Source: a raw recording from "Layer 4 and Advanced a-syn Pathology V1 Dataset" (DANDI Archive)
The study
Alpha-synuclein preformed fibrils, which seed Lewy-like aggregates, were injected into mouse primary visual cortex (V1), and neuronal calcium was imaged there in vivo: in layer 4 at 3-6 months after injection, and in another mouse line at an advanced stage of pathology (11-13 months).

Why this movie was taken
It is one of many runs collected to follow neuronal activity after injection; it was not chosen for what it shows. Live Scnn1a-Cre:GCaMP8s mouse 1780, 4 months after injection, spontaneous activity run, with no stimulus listed. The file does not say whether this mouse got fibrils or was a control. Two-photon imaging of GCaMP8s, targeted mainly to layer 4 excitatory neurons; it brightens when they fire and does not label aggregates. Left: fluorescence, fixed contrast. Right: same field, rise above each pixel's 30th percentile in this clip (dF/F, black 0% to white +126%); fine speckle is noise, embossed edges are tissue motion. Raw frames 531-1130 of 3005 at 10 Hz, averaged in fours: 150 frames, 0.4 s apart, 0 to 59.6 s. Frames rigidly aligned and smoothed; bleaching not corrected. Scale not recorded; the picture may be rotated or mirrored.

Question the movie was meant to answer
Which cells change in calcium signal during spontaneous activity, when and how often, and are the changes shared between cells?

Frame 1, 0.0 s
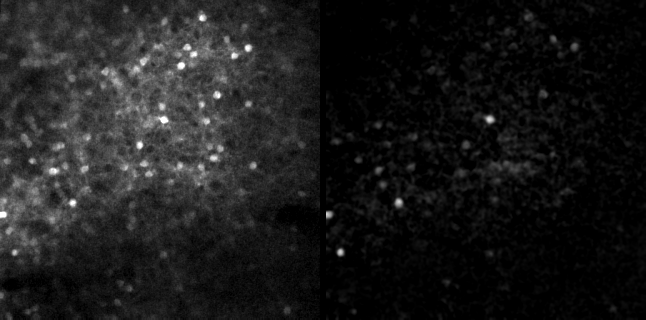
This is layer 4 of mouse visual cortex, where excitatory neurons normally receive thalamic input and, through recurrent connections, pass it on to other layers. When such a cell spikes, voltage-gated channels admit calcium, which binds GCaMP8s and brightens the soma; the signal outlasts the spikes, so each 0.4 s frame reports recent firing rather than single spikes. With no stimulus listed, the run tests which cells fire on their own and whether they fire together. In other work, alpha-synuclein fibrils seed aggregates that can disturb synapses and excitability, but this animal's treatment is unknown and aggregates are not labelled.

Labelled somata sit in a haze of neuropil, the mixed dendrites and axons, crowded into an oblique band, perhaps because expression is uneven or the plane cuts layer 4 at a tilt. Dark round gaps among them are probably unlabelled cells, and larger dark areas may be vessels.

At this moment activity is sparse. About four separated somata stand well above their own baselines, a dozen or so are weakly raised, and one neuropil patch is faintly elevated. Many other bright somata show little rise, so their brightness probably reflects resting calcium or indicator level. One frame cannot show whether the active cells started together.

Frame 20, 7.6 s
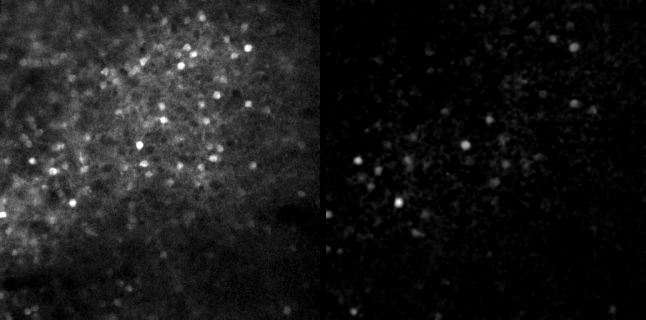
Layer 4 firing stays sparse but passes from cell to cell, with little sign of the whole population being recruited together. A central soma strongly active at the start loses half its rise by 1.6 s but rebounds at 3.6 s and again near 7 s, which suggests repeated bursts. Two near the edge run down more slowly, to about a quarter of their starting rise by 4.8 s, and one of them recovers. A soma on the lower side of the band is raised throughout, peaking at 1.6-4 s, dipping to half around 5-6 s and recovering by 7.2 s, so it too probably keeps bursting rather than decaying once. Another central cell also fluctuates and ends higher.

Other neurons join at different times: one beside the raised neuropil patch is up by 1.6 s, strongest at 3.6 s and fading by 6.4 s, while one on the far side of the band goes from weak to strong within one frame at 6.4 s. A few scattered somata brighten in that same interval, perhaps through shared input, but one coincidence could be chance. The neuropil patch is strongest between 1.6 and 4 s, then weakens gradually, probably as local axons and dendrites quieten.

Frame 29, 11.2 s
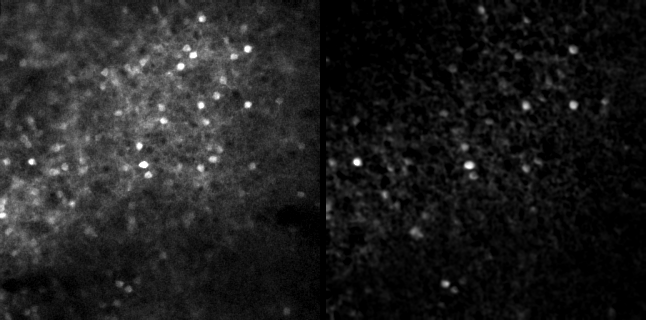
Layer 4 activity keeps being handed from neuron to neuron. The lower-side soma that was among the strongest at 7.6 s is down to half by 8.8 s and to about a third by 10 s, as expected if its firing slowed and calcium was cleared. A central soma stays roughly level until it dips at 11.2 s, while its close neighbour goes from weak at 8.8 s to very bright at 9.6 s and is only slightly dimmer at 11.2 s. That fast onset and held plateau suggest a burst followed by continued firing. Because the first soma does not change as its neighbour fires, the two probably do not simply share one drive.

The flank cell that switched on at 6.4 s dips at 7.6-8.0 s, returns to near the top of the scale by 8.8 s and holds it, so it is probably still spiking. Near the band's far end, another soma strengthens by 8.8-9.2 s and then declines slightly. A soma on the opposite flank builds from 9.2 to 10.4 s, and a small pair outside the band rises gradually, perhaps through common input. The faint, field-wide rise at 11.2 s has an embossed texture, so it may be tissue motion and not population-wide neuropil activity.

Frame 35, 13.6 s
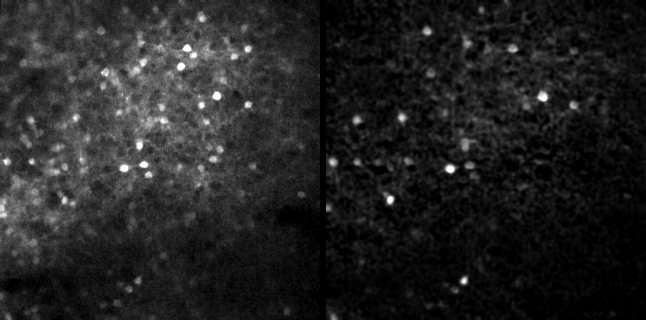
Layer 4 firing turns over again, and from 12.4 s it draws in more cells. The neuron that held its plateau to 11.2 s loses about half its rise by 12.0 s and then stays moderately active, while three close neighbours become active in a staggered order: one peaks at 12.0-12.4 s and fades, the central soma next to it, which had sunk by 12.0 s, fires again from 12.4 s and peaks at 13.2 s, and a third, almost silent at 12.4 s, climbs from 12.8 s to the top of the scale by 13.2-13.6 s. This could reflect local recurrent excitation, but separate inputs or chance would also fit.

The central soma shows thin, branching processes at 12.8-13.2 s that dim along with it by 13.6 s. They are probably its dendrites filling with calcium as spikes propagate back into them, although the tissue also moves slightly then and a focal shift could have helped reveal them.

Elsewhere, several scattered neurons rise from 12.4-12.8 s, and others, including one very bright soma, jump at 13.6 s. This looser clustering hints at partly shared drive, but most labelled cells stay quiet.

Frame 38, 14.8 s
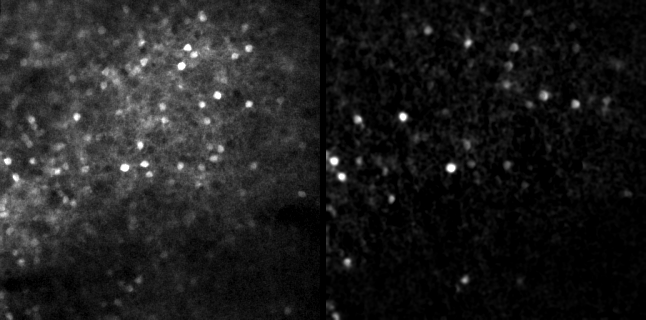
Layer 4 activity now splits into cells that keep firing and cells whose bursts are ending. The central soma that climbed to a strong rise by 13.6 s stays near its maximum through 14.8 s, and another soma in the band brightens by 14.0 s and holds. Because nearby somata decay within about a second, these plateaus more likely reflect continued spiking than slow indicator decay. The cell below the central group fades steadily to a weak rise, consistent with a brief burst followed by calcium clearance.

Recruitment remains staggered. One bright soma on the far side of the band starts dimming by 14.4 s, while its neighbour peaks at about 14.0-14.4 s. At the opposite edge, one cell is strong by 14.0 s, but the soma beside it appears only at 14.4 s and is very bright at 14.8 s, as a more distant cell also rises. Local excitation or separately timed inputs could explain this. A faint haze across the band falls by 14.8 s, perhaps neuropil quietening or slight focal motion.

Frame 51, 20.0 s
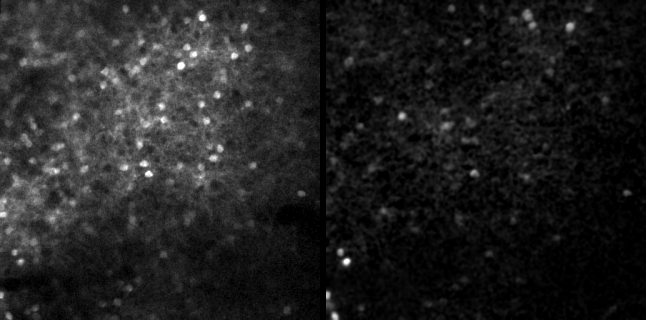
Layer 4 first recruits a scattered upper group at 15.2-16.0 s, then subsides across most of the band after 16.8 s, while a few neurons at its margins keep or start firing. About eight separated somata, several of them toward the band's far end, switch on within about two frames; one there goes from nearly silent to very strong by 16.0 s, with two close neighbours. Such timing hints at shared input, though a cluster of this size could also arise by chance. The far-end group remains active, more weakly, at 20.0 s.

The central soma holds its strong rise through 16.8 s, drops clearly by 18.0 s and has little left by 20.0 s. A second sustained cell in the band fades over the same period but keeps a modest rise, and the active pair at the near edge declines too. These overlapping declines could mean that a shared drive or local recurrent support has waned, although separate bursts ending by chance would also fit.

In the opposite corner, a soma weak at 18.4 s is very bright by 19.2 s, and its neighbour follows by 20.0 s. A cell beside the fading central soma also rises late, so firing has again moved to other cells. The faint central texture at 20.0 s may be neuropil or slight motion.

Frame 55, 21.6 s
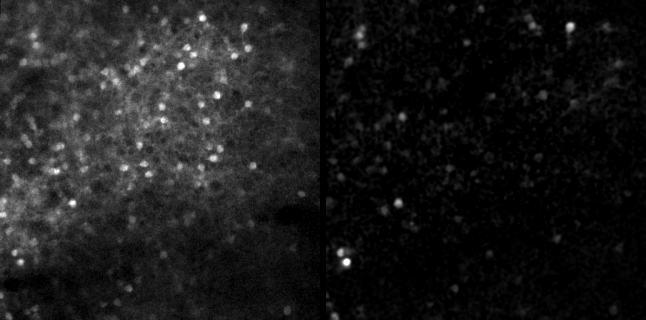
Layer 4 keeps exchanging active cells while background activity across the band probably falls. The diffuse rise over the band fades through 21.2 s and is mostly gone at 21.6 s. Neuropil axons and dendrites may be quietening, although a slight focal shift could contribute.

Individual neurons do not follow this decline together. The bright corner soma holds near its maximum throughout, and its neighbour stays moderately raised, so both are probably still spiking. The pair at the nearby edge fades, as does the lower central soma. One soma on the band's flank stays strong to about 20.8 s before dimming. Nearer the corner, another goes from barely raised at 20.8 s to bright at 21.2 s, suggesting a fresh burst.

A small cluster outside the band rises together from 20.4 s, peaks by 21.2 s and then weakens, which hints at shared local input. At the far end, a soma that had weakened rebounds at 21.6 s, with a thin extension that is possibly a calcium-filled dendrite.

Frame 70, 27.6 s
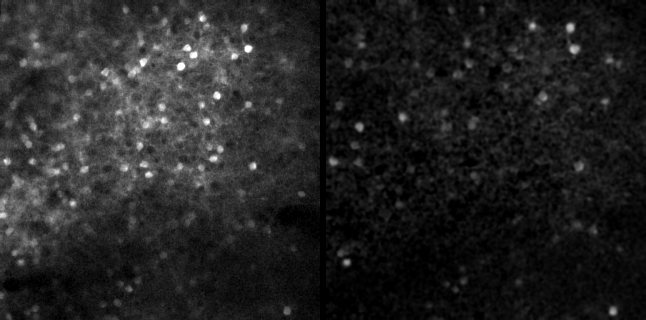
Layer 4 passes through a brief lull and then re-recruits, with more neurons and probably the neuropil becoming active together. By 23.6 s the diffuse rise is minimal and few somata are raised. The bright corner cell starts to decline and is much weaker by 25.6 s, and the nearby cell that burst at 21.2 s has returned almost to baseline.

Recovery is staggered. A soma on the band's flank, silent at 23.6 s, is strong by 24.8 s and stays active, while a close pair rises weakly at 24.8 s and brightens together by 25.6 s, which hints at common input. Other scattered neurons join at 25.6 s. At the far end, one soma dips at 24.8 s as its neighbour peaks, then rebounds by 26.4 s; a third is newly bright at 27.6 s.

The haze across the band also grows from 24.8 to 27.6 s. Axons and dendrites may be carrying increased shared drive, although motion could contribute. Recruitment remains partial, since many labelled cells stay quiet.

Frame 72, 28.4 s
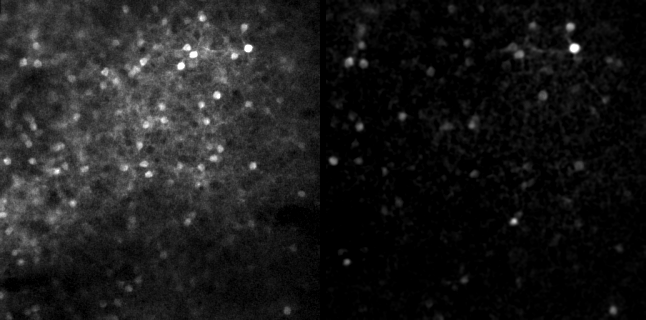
Layer 4 loses its diffuse activity within 0.8 s while individual neurons keep firing or start new bursts, so somatic firing and the background are again uncoupled. The haze fades by 28.0 s and further by 28.4 s, possibly as axons and dendrites quieten. However, its quick loss together with the mottled texture makes a motion or focus contribution more likely, which weakens the earlier suggestion of growing shared drive.

At the band's far end, one soma climbs to near the top of the scale by 28.0 s and holds, probably through renewed spiking. Its upper neighbour dims slightly, and the third cell, newly bright at 27.6 s, fades. By 28.4 s a thin process runs from the strongest soma toward another raised cell; it is probably a calcium-filled dendrite, though which cell owns it is unclear.

Elsewhere, two adjacent somata rise together across 28.0-28.4 s, hinting at common input, while a cell below the band jumps from weak to bright, apparently separately.

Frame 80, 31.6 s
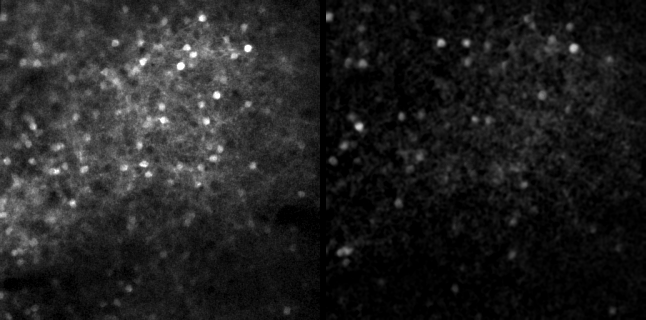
Layer 4 goes through a burst of partly shared recruitment near 30 s, the tightest clustering of onsets so far, and the background follows it rather than leading it. A flank soma, already moderately raised, jumps by 29.6 s and stays strong. Across 30.0-30.4 s, about a dozen separated neurons across and beyond the band switch on, one of them from almost nothing at 30.4 s. That is more than unrelated firing at these cells' own rates would usually give, and cell outlines stay steady, so a common input is likelier than chance or motion. Even so, most labelled cells do not take part.

The cells then leave separately. Two somata on the band's flank hold to 31.6 s, probably by continued spiking, while most of the others weaken from 31.2 s. The far-end soma stays near maximum to 30.0 s, then declines slowly; its thin process had faded by 29.6 s. The cell below the band decays steadily after its burst.

Haze builds over the band at 31.2-31.6 s as these somata dim. Because it is largely confined to the band, it more likely reflects axons and dendrites driven by other cells than a focal shift. A small pair near the corner brightens by 31.6 s.

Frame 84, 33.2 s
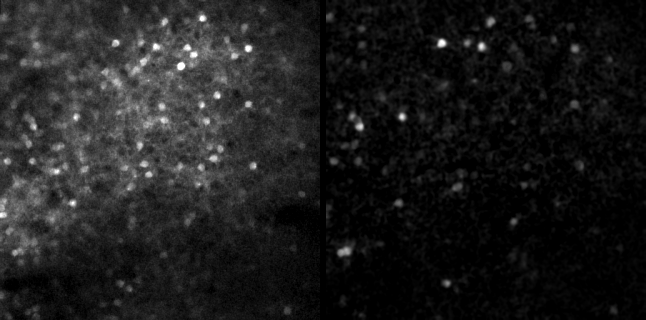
Layer 4 ends the episode that began near 30 s and begins a smaller, more local round of recruitment. Haze over the band falls by 32.4 s and stays low apart from slight flicker, while most leftover somatic rises shrink, consistent with less firing and calcium clearance.

At 33.2 s a small group on one flank switches on within about one frame. One soma that had sunk to a modest rise rebounds to near the top of the scale, a close neighbour jumps from weak to very bright, and a third nearby cell appears. The soma between the first two keeps fading, so any shared input or local excitation is selective. A distant cell outside the band also rises then, perhaps by chance.

Another soma behaves differently, climbing stepwise from 31.6 to 32.8 s and staying bright, probably through accumulating spikes. A central cell up at 32.0 s holds for about 0.8 s, then dims, while the far-end soma and the corner pair stay active.

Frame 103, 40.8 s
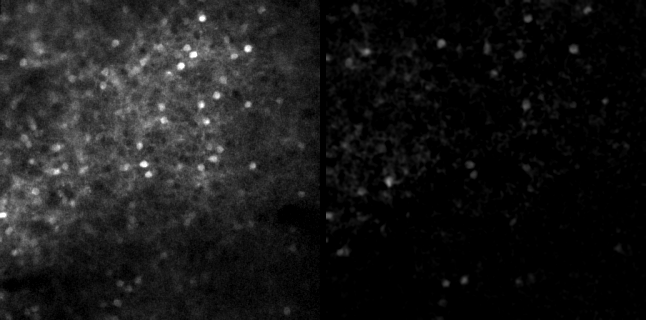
Layer 4 activity runs down from the 33 s round, interrupted by two small scattered recruitments. The flank group that switched on together separates as it decays: one soma remains near the top of the scale at 34.4 s and then fades slowly, keeping a weak rise at 40.8 s, while its bright neighbour is weak by 35.6 s. These different decays suggest that a shared onset gives way to each cell's own spiking. The corner pair is strongest around 34.4 s and declines through 38.4 s.

At 36.4-36.8 s about seven well-separated somata rise within two frames, including one on the lower side of the band with a faint process that may be a dendrite. Another four or five, some of them the same cells, rise together at 38.8-39.2 s. Such clusters hint at common input, but they are small and most cells ignore them. Two neighbours nearer the centre take turns, one modestly active from 34.4 to 38.4 s and the other clearly raised at 39.6 s, then dimmer, which argues against a single common drive.

By 40.8 s the background has dropped across much of the field but stays mottled on one side. Because several somata also change sharpness, a focal shift is likelier than network silence.

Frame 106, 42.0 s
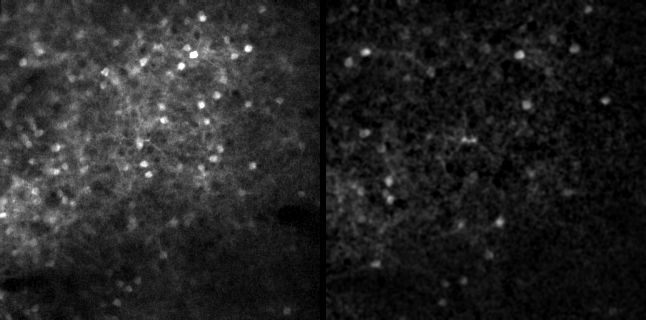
Layer 4 appears to recruit a scattered set of neurons after 41.2 s, but the imaged plane is moving at the same time. The background falls at 41.2 s, even in sparsely labelled tissue outside the band, and returns across the whole field by 42.0 s, while cell outlines and fine processes change. That supports a focal movement over a network silence followed by a neuropil surge.

Against this, several well-separated somata rise out of proportion to the haze. One in the upper band and another beyond its flank are bright by 41.6 s and hold, as does one below the band, while others appear only at 42.0 s. The near-simultaneous onsets could mean common input, but some of these cells may have moved into focus. A soma on the band's lower side peaks at 41.2 s, then dims slightly as its close neighbour switches on, so their bursts are staggered.

Near the centre, thin branching processes converge on a soma from 41.6 s, brightest beside it at 42.0 s. They are the same dendrites that showed at 12.8-13.2 s, but this time their soma does not brighten, so they have probably been brought into the plane rather than filled with calcium by spikes.

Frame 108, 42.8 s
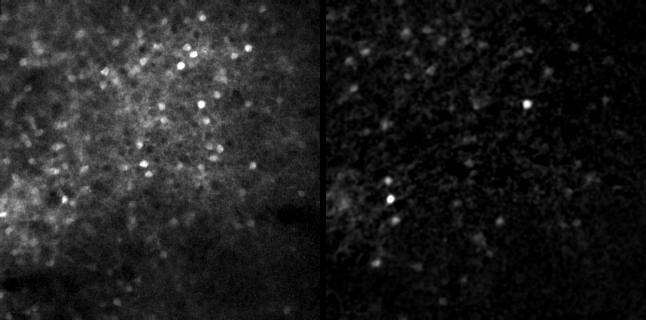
Layer 4 narrows from the scattered recruitment at 42.0 s to a few strongly firing neurons. A soma on the band's flank climbs at 42.4 s and is brighter still at 42.8 s. On the lower side of the band, the neighbour that switched on at 42.0 s jumps to near the top of the scale by 42.4 s and holds. Because both rise while the background falls, continued spiking explains them better than haze or focus. The cell next to the second soma stays moderately active and a third joins below it at 42.4 s, so this small group may share input or excite one another, although their onsets are staggered.

The bright upper-band soma loses more than half its rise over 0.8 s, the cell beyond the flank fades, and the central dendrites nearly vanish. The focal excursion seems to be ending, which weakens the earlier case for common input at 41.6-42.0 s, though calcium clearance could contribute. The field does not simply return to its former state: one side of it stays brighter relative to the other, so the plane has probably settled at a slightly different tilt, and some cells that now look raised or quiet may owe that partly to focus.

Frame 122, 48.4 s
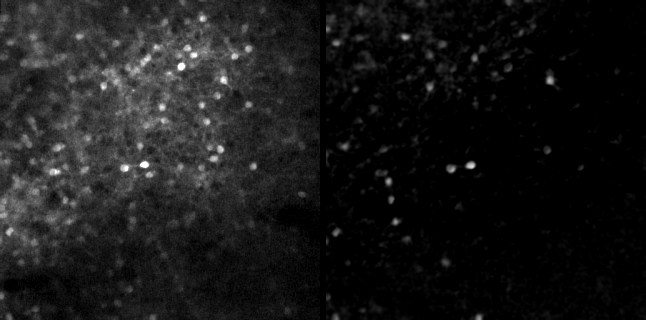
Layer 4 again shows local groups whose members become active close together but then follow separate courses. In the lower-side group, the soma that was only moderately active at 42.8 s is bright by 43.2-43.6 s and holds to 46.8 s, outlasting the neighbour that jumped first. Both are down to about half by 48.4 s, consistent with spiking slowing and calcium clearing. The band-flank soma had lost most of its rise by 44.8 s.

Two adjacent somata appear together by 44.8 s, suggesting common input or mutual excitation. One then strengthens while the other sinks to a weak rise by 46.0-47.6 s and rebounds at 48.4 s, so probably only the first kept firing throughout. A cell in the upper field is also up by 44.8 s and stays bright to 47.6 s.

The clearest burst comes near the flank: a soma almost silent at 46.4 s is very bright at 47.6 s, with short radiating processes that are probably calcium-filled dendrites. Both dim by 48.4 s, though embossed texture then suggests some motion.

The background stays about a tenth brighter on one side than before 40 s, so the small change of plane has lasted. A few somata held at a nearly constant rise on that side may therefore be newly in focus rather than firing steadily.

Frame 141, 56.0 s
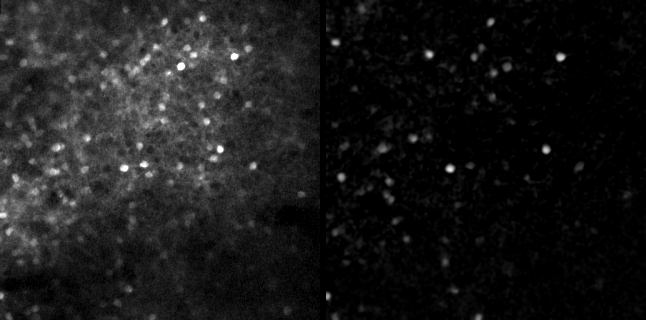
Layer 4 activity is again carried by long-lasting bursts in a few separated neurons. The adjacent pair diverges: the soma that was dimmer at 48.4 s reaches the top of the scale by 49.6 s and stays strong to 56.0 s, while its partner drops to a weak rise. Several seconds at this level probably mean continued spiking, as in this same soma's plateau at 13.2-16.8 s, and the partner's decline argues against one drive governing both.

Recruitment elsewhere is staggered. Two upper-field somata, weak at 49.6 s, turn bright one after the other, at 50.0 and 50.8 s, so any common input reaches them unevenly; one then stays strong to 56.0 s. A flank neuron, weak until then, jumps at 51.2 s to near maximum and holds, with a short process that is probably a calcium-filled dendrite; it only dims by 56.0 s. Another upper cell rises by 50.8 s, dips at 52.0 s and recovers to end bright at 56.0 s, suggesting repeated bursts.

By 56.0 s the early recruits are declining as other cells appear singly. The haze waxes and wanes without tracking these somata, so slight focal motion may contribute.

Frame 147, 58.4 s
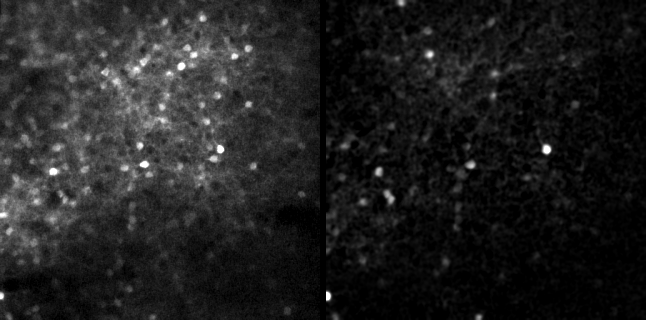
Layer 4 hands firing to new neurons again, and the switch is clearest between close neighbours. On the lower side of the band, a soma strong at 56.0 s is weak by 57.6 s, after a brief rebound, and almost at baseline by 58.4 s. The cell beside it climbs from a faint rise over 56.8-57.2 s and stays bright. An upper flank soma also fades over about two seconds, so both bursts probably ended as calcium was cleared.

Other cells keep spiking: a second flank soma dips at 56.4 s, rebounds by 56.8 s and stays strong, and an upper-band soma peaks at 56.8 s and stays active. In the lower-side group that fired at 42-48 s, a touching pair brightens together by 57.6 s, which hints at common input, while a nearby soma strengthens later, at 58.4 s. At the field's upper edge another soma goes from silent to bright within one frame at 58.4 s.

At 58.4 s a haze with fine strands spreads through the upper band without matching somatic recruitment. The sparsely labelled tissue below the band does not brighten, so it may be active neuropil, but a focal shift could also reveal it.

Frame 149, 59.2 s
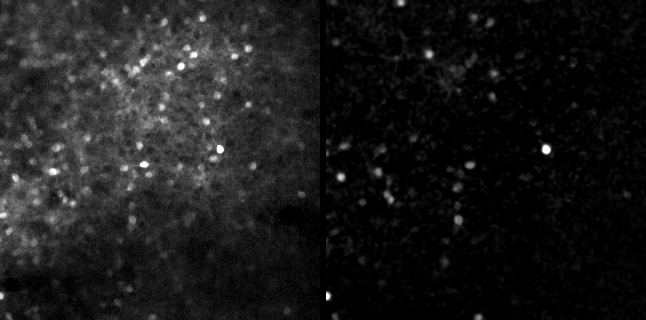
Layer 4 nears the end of the clip as it began, with a few neurons firing strongly while others drop out and new ones join. The flank soma stays near maximum throughout, so it has probably kept spiking. The lower-side soma that took over from its neighbour loses about a third of its rise by 59.2 s, probably through slower firing and calcium clearance. The touching pair and the soma beside it that had strengthened late also dip, but they do so in the same frame as the whole background, so their firing need not have changed.

At the near edge of the band, a soma only weakly raised at 58.4 s is bright by 58.8 s and slightly brighter at 59.2 s. Its rise starts before the background changes, which supports a real burst, and this is the neuron that last fired strongly at 14.4-14.8 s. Another cell, below the band, brightens mainly at 59.2 s.

The upper-band haze persists at 58.8 s, but by 59.2 s the background falls across most of the field as several faint somata appear. Cell outlines stay steady, so neuropil quietening and a slight focal change remain equally open, and the below-band cell's jump is less certain than the near-edge burst.

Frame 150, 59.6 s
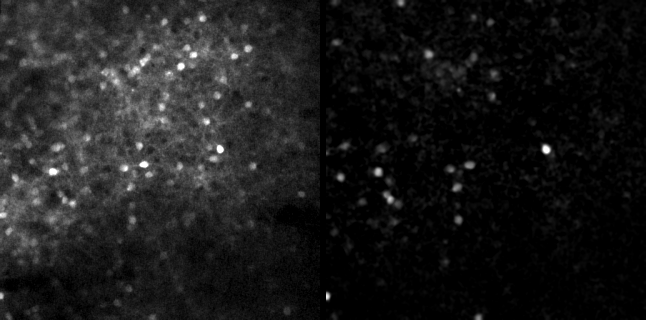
Layer 4 reaches the end of the clip still trading activity between a few neurons, with no population-wide event. On the lower side of the band, the soma beside the touching pair rebounds to a strong rise, the pair brightens slightly, and a weak neighbour appears next to them. So soon after their shared dip at 59.2 s, this suggests that their firing had not really slowed and that the dip came partly from the fall in background. Nearby, one soma climbs from faint to moderate and another strengthens, so renewed spiking is plausible in both groups.

Not every cell recovers: the near-edge soma that had just burst loses about a quarter of its rise, consistent with brief firing, while the below-band cell stays about as raised as before. The flank soma stays near maximum, probably still spiking. Faint upper-band haze persists without matching somatic recruitment. Over the minute, sharing was weak and partial, clearest as scattered cells starting together near 30 s, and the data cannot link it to synuclein pathology.

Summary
Layer 4 excitatory neurons fire without a listed stimulus; spikes admit calcium, GCaMP8s brightens, and the signal falls within about a second or more once firing slows. Over the minute, activity stayed sparse and kept changing hands: of about 120 somata that were ever clearly active, only 2 to 17 were strongly raised in any frame. Four strong somata at 0.0 s gave way to others by 7.6-11.2 s. Recruitment widened from 12.4 s and again at 15.2-16.0 s, then subsided by 20.0 s except at the band's margins. After a lull near 23 s, firing recovered. At 30.0-30.4 s about a dozen separated neurons started together, then left separately; a flank group switched on at 33.2 s and a scattered set at 36.4-36.8 s. Activity ran down by 40.8 s. Rises at 41.6-42.0 s coincided with a focal movement that probably left the plane slightly changed for the rest of the clip. From 48.4 s a few neurons held high signals for seconds, probably through continued spiking, and the clip ended at 59.6 s with the flank soma near maximum.

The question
The movie answers this partly. It shows which visible cells change and roughly when: compare 0.0, 20.0, 31.6, 48.4 and 59.6 s. Part of the difference between frames before 40 s and after 43 s may come from the change of plane, since several cells often active before it were never raised afterwards. As for how often, about half of the active somata had one clear episode in the minute and about two fifths had two or more; half of all rises above 40% lasted 0.8 s or less, a tenth lasted more than 4 s, and spikes cannot be counted. Sharing was weak. Pairs of cells were correlated slightly above chance in the first 40 s, at short and long distances alike, and close neighbours did not clearly start together more often than chance. The best case for shared drive is 30.0-30.4 s, when 13 somata switched on; shuffling each cell's timing rarely gave more than 10, though the margin depends on the threshold. No population-wide burst was convincing, and treatment is unknown, so pathology cannot be addressed.

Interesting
1. Some neighbouring somata start close together, then diverge, as at 33.2-35.6 s and 44.8-56.0 s. Shared input may start such bursts while each cell's synapses or excitability set their duration. Individual cases are clear, but over the minute neighbours showed no significant excess of joint onsets, so I hold this weakly. The full 3005 frames, motion-corrected and tested against time-shuffled data, would give more power; paired recordings could test connections.

2. Some neurons hold strong signals for seconds, such as the adjacent-pair soma at 49.6-56.0 s, which also held a plateau at 13.2-16.8 s. This could mean sustained spiking, or unusually slow calcium clearance or high indicator level. Sustained spiking seems likelier, because other cells decay faster. A few very steady rises that began near 42 s may instead be cells brought into focus. Simultaneous cell-attached recording would decide.

3. Some neurons fire again after long silences, such as the near-edge soma active at 14.4-14.8 s and again at 58.8-59.2 s. A recurrently active subset may carry much spontaneous firing, but of the four strong somata at 0.0 s only one was clearly raised at 31.6 s, so confidence is low. Tracking all frames and later sessions, with running and pupil measured, would test whether membership is stable or follows behavioural state. In layer 2/3 of somatosensory cortex, mice seeded with alpha-synuclein fibrils showed more spontaneous activity and synchrony [PMC8643497], so the same measures in known fibril and control animals would be the useful comparison.

